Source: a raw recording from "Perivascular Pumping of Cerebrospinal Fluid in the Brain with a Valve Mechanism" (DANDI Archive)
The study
The authors image penetrating branches of the middle cerebral artery in living mice by two-photon microscopy, at two depths (0 and 100 µm), with whisker air puffs used to study the blood-flow response to neural activity. They ask how arterial wall motion could move cerebrospinal fluid along the spaces around these vessels.

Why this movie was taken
It is one of many recordings collected to follow the artery before, during and after stimulation; it was not chosen for what it shows and may be uneventful. Female C57BL/6JRj mouse, 92 days old, cerebral cortex. Depth 100 µm, the deeper plane, according to the session name (the file's stock description says 0 µm). One grayscale panel: FITC dye in the blood makes vessel lumens bright, so their width reports diameter. The round profile near the centre is the penetrating artery in cross-section; other vessels lie around it. Baseline 0-30 s, air puffs 30-60 s (protocol timing), no stimulus 60-89 s. 178 frames, each averaging 57 raw frames (0.5 s), so heartbeat pulsation is not resolved. Fixed contrast, 3x enlargement, no correction for motion or bleaching; comb-like edges are a scan artefact. Scale not recorded. The tissue and fluid outside the vessels are not labelled.

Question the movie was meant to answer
Does the diameter of the artery's lumen change during or after whisker stimulation, and if so, when and in which direction?

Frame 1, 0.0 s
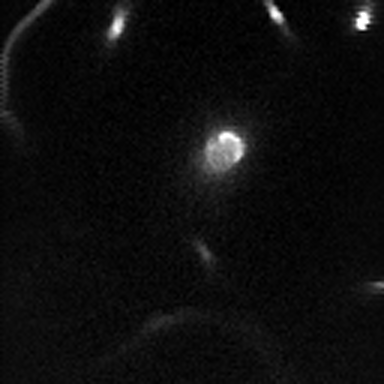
A penetrating arteriole, a branch of the middle cerebral artery, is carrying blood down into the cortex and is cut across here about 100 µm below the surface. FITC fills the plasma, so the round profile is the lumen. The wall is unlabelled: endothelium, a ring of smooth muscle that sets the diameter, then the perivascular space and astrocyte endfeet. In other work, active neurons, with astrocytes and endothelium contributing, release signals that relax this muscle within a second or two of whisker stimulation, and the arteriole widens. A wider artery should squeeze the fluid space around it, and slow recoil should refill it, which is why wall motion might move cerebrospinal fluid.

At baseline, before any air puff, the artery is open and perfused, slightly oval, with plasma dye brighter along one side of the rim than in the core. Red cells exclude dye, so a cell-rich core beside a plasma layer could explain this, though uneven optics or a tilted vessel could too. The thin segments around it are probably capillaries and small branches passing through the plane, and the faint arc is a vessel mostly out of focus. They offer a check: tissue movement should shift them together with the artery, whereas dilation should widen its lumen alone. One frame cannot reveal muscle tone.

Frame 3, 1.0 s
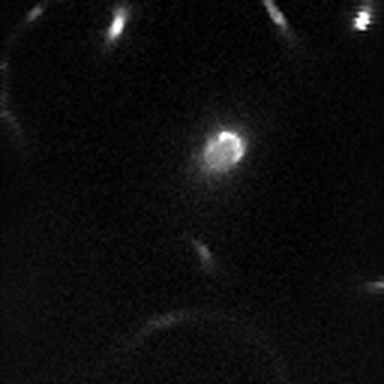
The artery holds its diameter through this first second of baseline: its lumen and lopsided bright rim look much the same, with edge differences too small to call a change in muscle tone. The clearest change is in the thin curved vessel at the edge of the field, probably a capillary. Its dye column was continuous, dimmed by half a second, and is now broken into a short bright stretch, a nearly dark stretch and a faint remainder.

Red cells exclude FITC and nearly fill a capillary, so a train of them has probably replaced plasma there, leaving a plasma gap as the bright piece. In other work capillary red cells often move fast enough to blur within half a second, so this patchiness suggests a dense train or briefly slow flow. A slight focus shift could contribute, since another thin segment also dims, but it would less easily break one vessel into patches. Fading dye here therefore does not show constriction.

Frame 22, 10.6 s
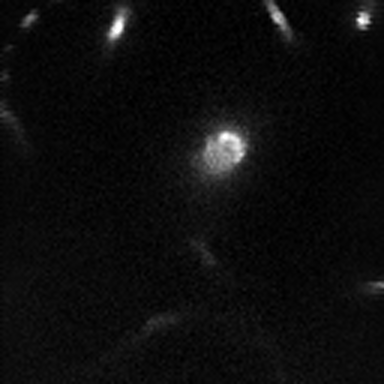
The artery widens by about 3% over the first five or six seconds of baseline and then holds a steady oval lumen to 10.6 s. Smaller rises of the same kind open other recordings from this study, so much of it probably belongs to the start of a recording rather than to smooth muscle relaxing here. The plasma-bright crescent stays on the same side, which fits a lasting flow or optical asymmetry rather than passing cells.

The curved edge capillary has nearly stopped flowing. Its lit stretches keep their lengths and creep together along the course, away from the upper field border, by only about a tenth of the artery's width in eight seconds, with a brief joint nudge forward between 9 and 10 s. Plasma pockets held between packed red cells would move like this, whereas tissue drifting in depth would change their lengths. The capillary nearest the artery dims only in the last half second, and the arc dims unevenly, which red-cell traffic or slight focus flicker could explain.

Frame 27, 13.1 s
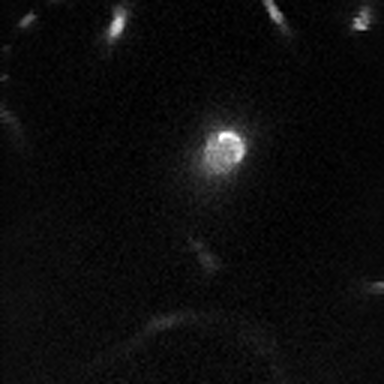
The artery keeps its resting calibre through another 2.5 s of baseline, so its smooth muscle shows no net change in tone. The plasma-bright rim stays on the same side and looks crisper at the end, without the lumen's outline moving.

The livelier behaviour is in the capillary nearest the artery. It brightens within half a second, stays bright for about a second, then fades to a faint, longer streak as its brightest part slips away from the artery. A plasma-rich stretch between red cells, moving slowly enough to be seen in half-second frames, would do this. The thin branch across the field shortens, dims and partly recovers on a different schedule, and the spot-like vessel near the corner dims to about half its brightness while the arc changes little. This lack of common timing points to local red-cell traffic more than to a shared shift in tissue depth. None of it requires these vessels to change diameter.

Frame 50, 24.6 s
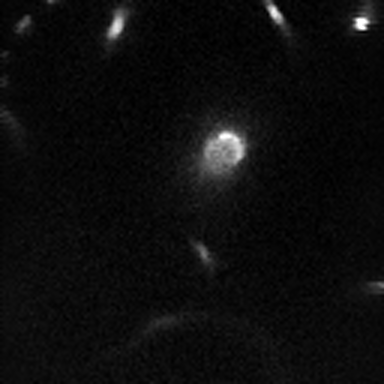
The artery keeps its resting calibre through another 11.5 s without stimulation: its lumen varies by only a percent or two, with no lasting change in smooth-muscle tone. This gives a steady reference for judging any response to the air puffs, due at 30 s.

The capillary nearest the artery shows a slow passage of cells. A short dark gap divides its faint streak, then slides along the vessel away from the artery, while the plasma stretch behind it brightens and lengthens into place by about 17-20 s and stays lit. A red cell group, or a single slow white cell, creeping along the capillary would do this; the dye cannot tell them apart. This supports the slow plasma movement suggested just before, and needs no dilation.

The curved edge capillary keeps creeping too. Its lit stretch holds its length and moves less than a fifth of the artery's width, and a second plasma stretch begins to enter from the field border. The artery does not follow, so this is movement of blood within a nearly stalled vessel.

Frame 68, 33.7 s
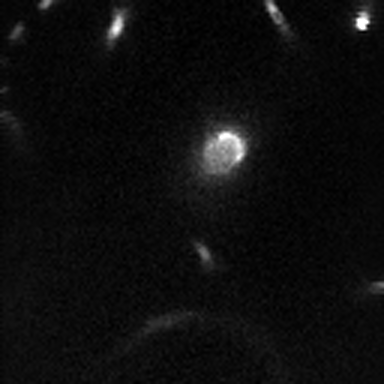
The artery does not visibly dilate in the first seconds of whisker stimulation. Its lumen keeps the same width to within one or two percent through the last baseline seconds, past the scheduled puff onset at 30 s and on to 33.7 s, with the plasma-bright rim on the same side. In other animals of this study the same puffs widen the penetrating artery by more than 10%, beginning between 2 and 4 s after the scheduled onset, so a large, prompt response is absent here but a slower one could still come. The puffs may also drive cortex that this artery barely serves.

The curved edge capillary continues its slow creep. The lit stretch slips along the vessel without changing length, by about a fifth of the artery's width in nine seconds, and the plasma stretch behind it lengthens in from the field border while the dark gap between them keeps its length. Packed red cells and plasma are therefore moving as one slow column; the artery and its neighbours stay put, which argues against tissue drift. The creep began well before 30 s, so it is not a stimulus response.

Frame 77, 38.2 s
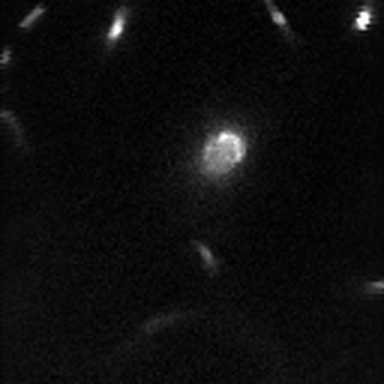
The artery shows no clear dilation about 8 s into the scheduled puffs. Its lumen is on average 1-1.5% wider between 33 and 36 s and back at its baseline width by 38 s, a change no larger than its resting fluctuations. A small early relaxation of its smooth muscle is therefore possible but not shown, and a prompt, large response is ruled out.

The probable capillary at the field edge shows the real change. Two plasma stretches slide along its curved course in the same direction, keeping the dark gap between them. They speed up after 35 s and jump by about half the artery's width between 35.7 and 36.7 s, then almost stop. Nearby vessels and the artery do not shift with them. This is what plasma pockets separated by packed red cells would do, creeping in steps through a nearly stalled capillary. In other work, cortical capillaries stall briefly, mostly for less than 8 s (PMC10495839), and adhering neutrophils may cause the longer stalls, but none can be identified here. The movement began before the puffs, so its faster step cannot be credited to them.

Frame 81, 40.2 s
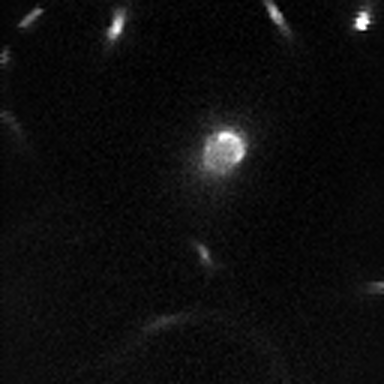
The artery still shows no clear dilation about 10 s into the scheduled puffs. Its lumen keeps its baseline width to within one or two percent and looks slightly rounder at the end, a difference within the flicker of its soft lower edge. The plasma-bright rim becomes a smoother crescent from about 39 s without the outline moving outward, so it reports dye distribution or focus rather than muscle relaxation.

The curved edge capillary is now fully stalled: its two plasma stretches and the dark gaps between them stay where the last step left them. The other small vessels flicker independently. The faint arc shows more of its far limb, the thin branch lights up farther along its length and the capillary nearest the artery shifts slightly, but each does this from frame to frame throughout, and their brightness does not rise and fall together. Local red-cell traffic explains that better than a change in tissue depth.

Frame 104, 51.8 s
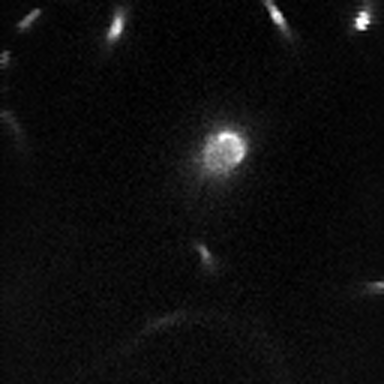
The artery widens slightly in the second part of the puffs: its lumen averages 2-3% above baseline between about 43 and 50 s, touching 4% for a moment, then eases. That is a little beyond its resting fluctuations, so a weak relaxation of its smooth muscle is possible, but it comes 13 s after the scheduled onset and one trial cannot separate it from spontaneous vasomotion. Other animals of this study widen by more than 10% within a few seconds.

The thin branch at the far field edge almost loses its plasma signal from about 41.3 to 43.3 s. Individual lit fragments become visible as it darkens, so red cells probably packed and slowed there; it is continuous again by 44 s and stays about half as bright again as before. Its neighbours do not dim with it, which places the event inside that vessel.

The curved edge capillary stays stalled. Its two plasma stretches advance by only about a twentieth to a tenth of the artery's width in almost 12 s, keeping their lengths, while the vessels around it go on flickering normally. Stimulation has not restarted its flow.

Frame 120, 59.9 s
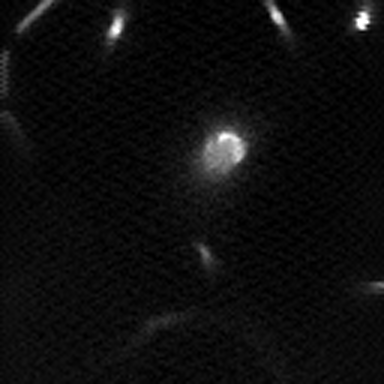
The artery eases back: its lumen is still 1-2% wide just after 51.8 s and at its baseline width from about 56 s to the scheduled end of the puffs. Its smooth muscle has therefore shown, at most, a weak relaxation of a few percent during stimulation.

The abrupt change is in the curved edge capillary. Its plasma stretches barely move until 58.4 s, completing about 22 s of stall. At 58.9 s the whole course lights up evenly and more dimly for one frame, and by 59.4 s it is broken again, with longer lit stretches and gaps at new places that hold to 59.9 s. Moving red cells averaged with plasma would give such an even column, so the packed cells were probably released, ran for about half a second and jammed again. Neighbouring vessels and the artery hardly shift, which favours flow over tissue movement, and the release comes before the recording's grain coarsens at 59.9 s. It falls just before the scheduled stimulus end, but a single event cannot tie the two together.

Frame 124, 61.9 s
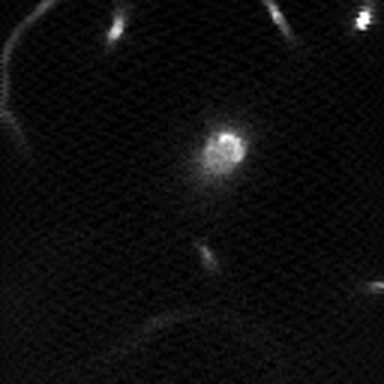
The artery keeps its calibre for the first two seconds after the scheduled end of the puffs, so its smooth muscle shows no visible rebound constriction or late dilation. The plasma-bright rim turns a little more hooked at the end without moving the lumen outline, so it reports dye distribution or focus rather than tone.

The curved edge capillary moves on in two steps. Its lit stretches stay separated by the same dark gap until about 61 s. At 61.4 s both edges of the gap have advanced along the course, by about a fifth of the artery's width, and by 61.9 s the whole vessel is continuously but more dimly lit. Packed red cells that had displaced plasma probably crept forward and then ran, so that flowing cells and plasma average to an even column. The artery shifts by about 2% of its own width at this moment, so the tissue did move slightly, but far too little to close the gap. The same vessel was continuous at the start of baseline, so timing alone cannot link this to the puffs ending.

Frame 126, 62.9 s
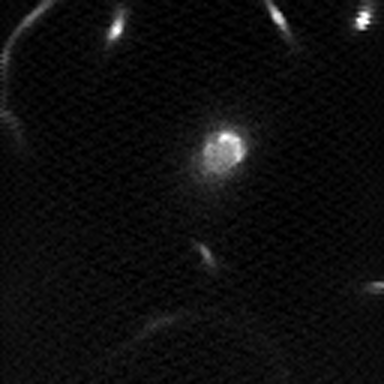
The artery keeps its calibre three seconds after the scheduled end of the puffs: its lumen outline and plasma-bright rim vary only within flicker, so its smooth muscle shows no late relaxation or rebound constriction.

The curved edge capillary switches between two states. Its even dye column breaks at 62.4 s into lit stretches with dark gaps, then is continuous again at 62.9 s, brighter along its upper course. Packed red cells probably slowed or paused there for about half a second, leaving plasma pockets visible, then moved on, so that cells and plasma averaged out again. My last note's resumed flow was therefore not a lasting recovery; stop-and-go traffic fits better. One broken frame cannot show direction or speed.

The arc loses some of its far limb and the capillary nearest the artery thins and shifts slightly, so a small tissue movement may contribute, but it would less easily open and close gaps within one vessel.

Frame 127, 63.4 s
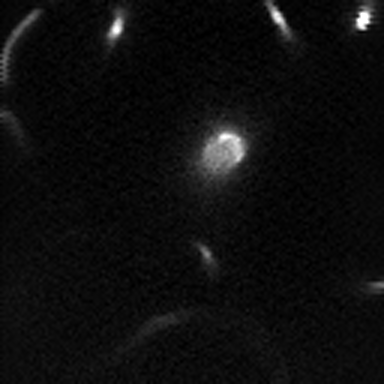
The artery keeps its calibre about 3.5 s after the scheduled end of the puffs. Its core looks more even and its plasma-bright rim smoother, but the lumen outline holds, so its smooth muscle shows no late relaxation or rebound constriction.

The curved edge capillary falls back to its broken state within half a second: a dark gap reopens midway, and its upper end also goes dark at the field border, leaving a separate lit stretch between. Packed red cells that have slowed or stopped would displace plasma in both places. Both ends of the lit stretch are blunt, as plasma beside packed cells would be. The faint arc also changes, but its far limb varies by this much from frame to frame without following the capillary, and the artery moves by less than a hundredth of its width between these frames, so tissue movement is a poor explanation. The recording's grain is finer again now, which changes the background but cannot create gaps in one vessel. There is no sign of capillary constriction.

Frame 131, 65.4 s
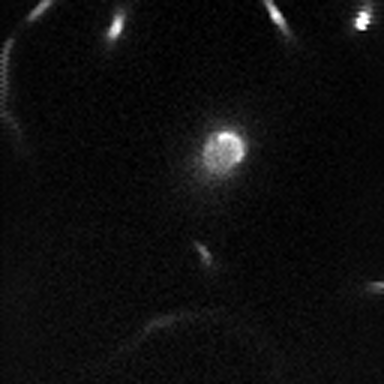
The artery keeps its resting calibre about 5.5 s after the scheduled end of the puffs, so its smooth muscle shows no late relaxation or rebound constriction. By 65.4 s its core is darker against the plasma-bright rim and the outline looks slightly rounder, but its width stays within one or two percent.

The curved edge capillary holds its broken pattern for about a second, then changes in one step. At 64.9 s its upper end lights up to the field border, and by 65.4 s a dark gap sits farther down its course while the lower gap has filled. Packed red cells probably stayed nearly still, then advanced away from the upper border, with plasma following behind them and the plasma stretch ahead pushed on. The direction is the same as the creep seen before and during the puffs, and neither the artery nor the other vessels shift with the step, so stop-and-go flow is the better reading. Nothing ties the step to the stimulus.

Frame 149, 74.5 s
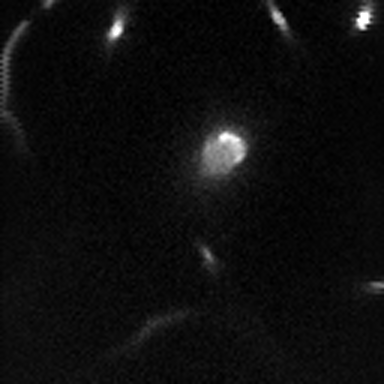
The artery holds close to its resting calibre until about 71 s, then its lumen averages 2-3% wider to 74.5 s. The change is about as large as the one midway through the puffs and appears 11 s after the scheduled end, without any stimulus, so slow spontaneous vasomotion is a likelier cause than a delayed response. It shows no rebound constriction.

The curved edge capillary moves in steps. By 66.9 s it has one dark gap near its upper end and another midway, and both stay put until 68.4 s. After one blurred frame, by 69.4 s both lie farther down the course, each moved by about half the artery's width, with their spacing kept. By 71.4 s the column is nearly continuous, and then only an upper gap returns. Two gaps that jump the same distance together are packed red cells advancing with the plasma between them; a depth shift would not preserve their pattern. The artery and nearby segments barely move, so stop-and-go flow is well supported here, although the last upper gap may be a newly entered group.

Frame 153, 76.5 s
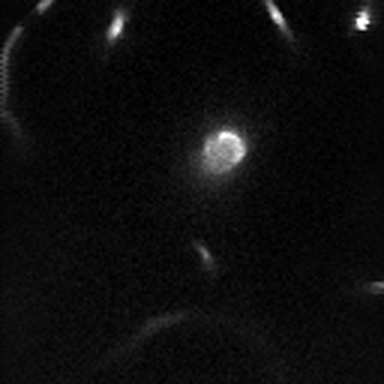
The artery stays about 2% wider than at baseline, more than 16 s after the scheduled end of the puffs. Its plasma-bright rim stays on the same side, and its soft lower edge spreads and tightens from frame to frame. A change this small and this late is more like resting vasomotion than a response to the whiskers.

The curved edge capillary changes gradually this time. Its upper dark gap slides along the course away from the field border by about a fifth of the artery's width in two seconds and keeps the same length, as the plasma stretch behind it lengthens into view and the lit column ahead shortens at its near end. A packed group of red cells creeping along with plasma on either side would do this, and here a single gap can be followed frame by frame. The arc shows more of its far limb and the capillary nearest the artery shifts slightly, but these vary on their own schedule, and tissue drift would not carry a gap of constant length along a vessel that itself stays in place.

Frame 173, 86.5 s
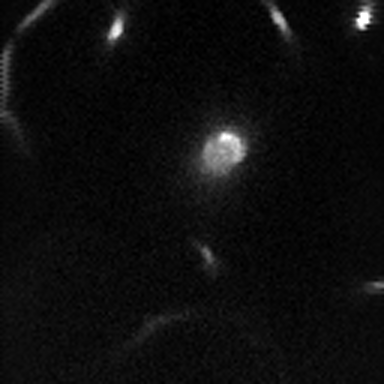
The artery returns from its slight widening: its lumen is 2-3% above baseline until about 82 s and back at its resting width by 85 s, 25 s after the scheduled end of the puffs. Its rim is less crisp and its core more even in the last frame. Neither stimulation nor recovery has brought more than small, passing changes in smooth-muscle tone. This does not prove the artery unresponsive, and it says little about heartbeat-driven wall motion.

The curved edge capillary goes on moving in the same direction, partly by creep and partly by a jump. The dark gap creeps until 78.0 s, blurs out for one frame at 78.5 s, and by 79.0 s sits about a fifth of the artery's width farther down the course. It then creeps very slowly until 86.0 s, with the plasma stretch behind it lengthening, and is shorter and fainter at 86.5 s as it starts to move again. Both edges of the gap travel the same way, which fits packed red cells pausing, creeping and lurching; a depth shift would more readily widen or narrow the gap in place.

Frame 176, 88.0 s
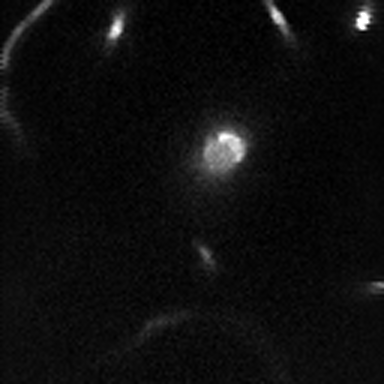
The artery holds its calibre almost to the end of the recording, 28 s after the scheduled end of the puffs. Its plasma-bright rim sharpens into a crescent around a more even core and its soft lower edge tightens, but this has come and gone before, so it is no sign of constriction.

The curved edge capillary ends its slow creep with a quick step. Its dark gap fills by 87.0 s, and by 87.5 s a gap of similar length sits about one artery width farther down the course, in the direction of the earlier creep, then stays put. Packed red cells probably lurched forward and paused again; the continuous moment between could be their blurred passage. Because that moment breaks the tracking, however, the new gap may not be the old one. The tissue moves sideways slightly at this time, but by only about 2% of the artery's width, much too little to carry the gap so far.

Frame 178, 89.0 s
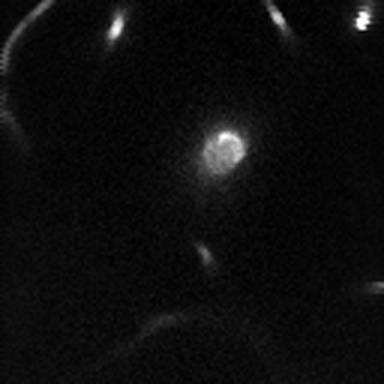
The artery ends the recording at its resting calibre, 29 s after the scheduled end of the puffs. Its plasma-bright rim thins slightly and its soft lower edge spreads a little, but the lumen's width stays within one or two percent. For this recording, then, there is no sustained or large dilation or constriction during or after stimulation, only passing increases of 2-3% with and without puffs. Heartbeat-driven wall motion would escape this view, and nothing here shows whether fluid moved around the vessel.

The curved edge capillary creeps once more. Its upper lit stretch reaches slightly farther along its course, and the far edge of the dark gap advances by about the same amount, roughly a tenth of the artery's width in a second, while the stretch beyond dims. The gap lies where the vessel runs along the field border, but the tissue hardly moves sideways and the border course on either side stays lit, so slowly creeping red cells explain this better than cropping at the edge.

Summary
A penetrating arteriole carries blood into the cortex, and smooth muscle around its unlabelled wall sets its diameter. In other work, active neurons and neighbouring cells trigger that muscle to relax, and simulations suggest that such dilation moves fluid in the space around the vessel (PMC7441569). Here the artery stays open and slightly oval through baseline (0-30 s), air puffs (30-60 s) and recovery (to 89 s), with its plasma-bright rim on one side. After a small rise in the first seconds, shared in part by other recordings, its width changes only by a few percent: about 2-3% wider at 43-50 s and again at about 71-82 s.

The small vessels change more. A curved capillary at the field edge flows at 0 s and is nearly stalled from 1.0 s. Its plasma stretches creep along it at constant length, jump by half the artery's width at 35.7-36.7 s, and then stand almost still until 58.4 s. Flow breaks free at 58.9 s for about half a second, and stop-and-go steps in the same direction follow to the end. The capillary nearest the artery passes one slow dark gap at about 13-20 s, and a thin branch empties of plasma at about 41.3-43.3 s. Tissue movement is too small to explain these events.

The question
The artery shows no large or sustained dilation or constriction during or after whisker stimulation. Its lumen is 1-1.5% wider at 33-36 s, within resting fluctuation, and 2-3% wider at 43-50 s, slightly beyond it, then back to baseline by about 56 s. A similar rise at about 71-82 s comes without puffs, so neither can be credited to the whiskers from one trial. Resting scatter is about 1% from frame to frame, so a sustained change above about 2% would have been detected. The method does find responses elsewhere: two other animals widen by more than 10%, beginning 2-4 s after the scheduled onset, and this artery widens by about 3% at 33-36 s in another recording. The weak outcome is therefore particular to this artery and trial; a small response is not excluded. The puffs are known only from protocol timing, and no neural response was recorded. Heartbeat motion and fluid movement are not tested.

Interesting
1. Capillary stalling beside a steady artery. The edge capillary's gaps have blunt ends, keep their length and move together, as packed red cells would. In another recording of the same field this capillary also stands still, for about 26 s, and then flows to the end; that restart came before the puffs. In other work most stalls last under 8 s (PMC10495839), and capillary oxygen falls during them (PMC12340613), so this vessel's neighbourhood may be supplied unevenly. Confidence that blood is stalling and stepping is high; the cause is unknown. Labelled white cells and fast line scans would test it.

2. A lasting bright crescent in the artery. Plasma dye may be richer along one wall, perhaps because a nearby bend or branch skews red-cell flow, giving unequal wall shear. It lies on the same side in another recording of this artery. Confidence is low, since tilt or optics could do this. Labelled red cells, a depth stack and imaging after rotating the animal would separate these.

3. Few capillaries beside the artery. The nearest probable capillary lies about two lumen widths from its edge. In other work, capillaries are absent around diving arterioles, which supply oxygen directly to that tissue (PMC9642908). Confidence is low to moderate from one plane; a volume stack with oxygen measurements would test it.

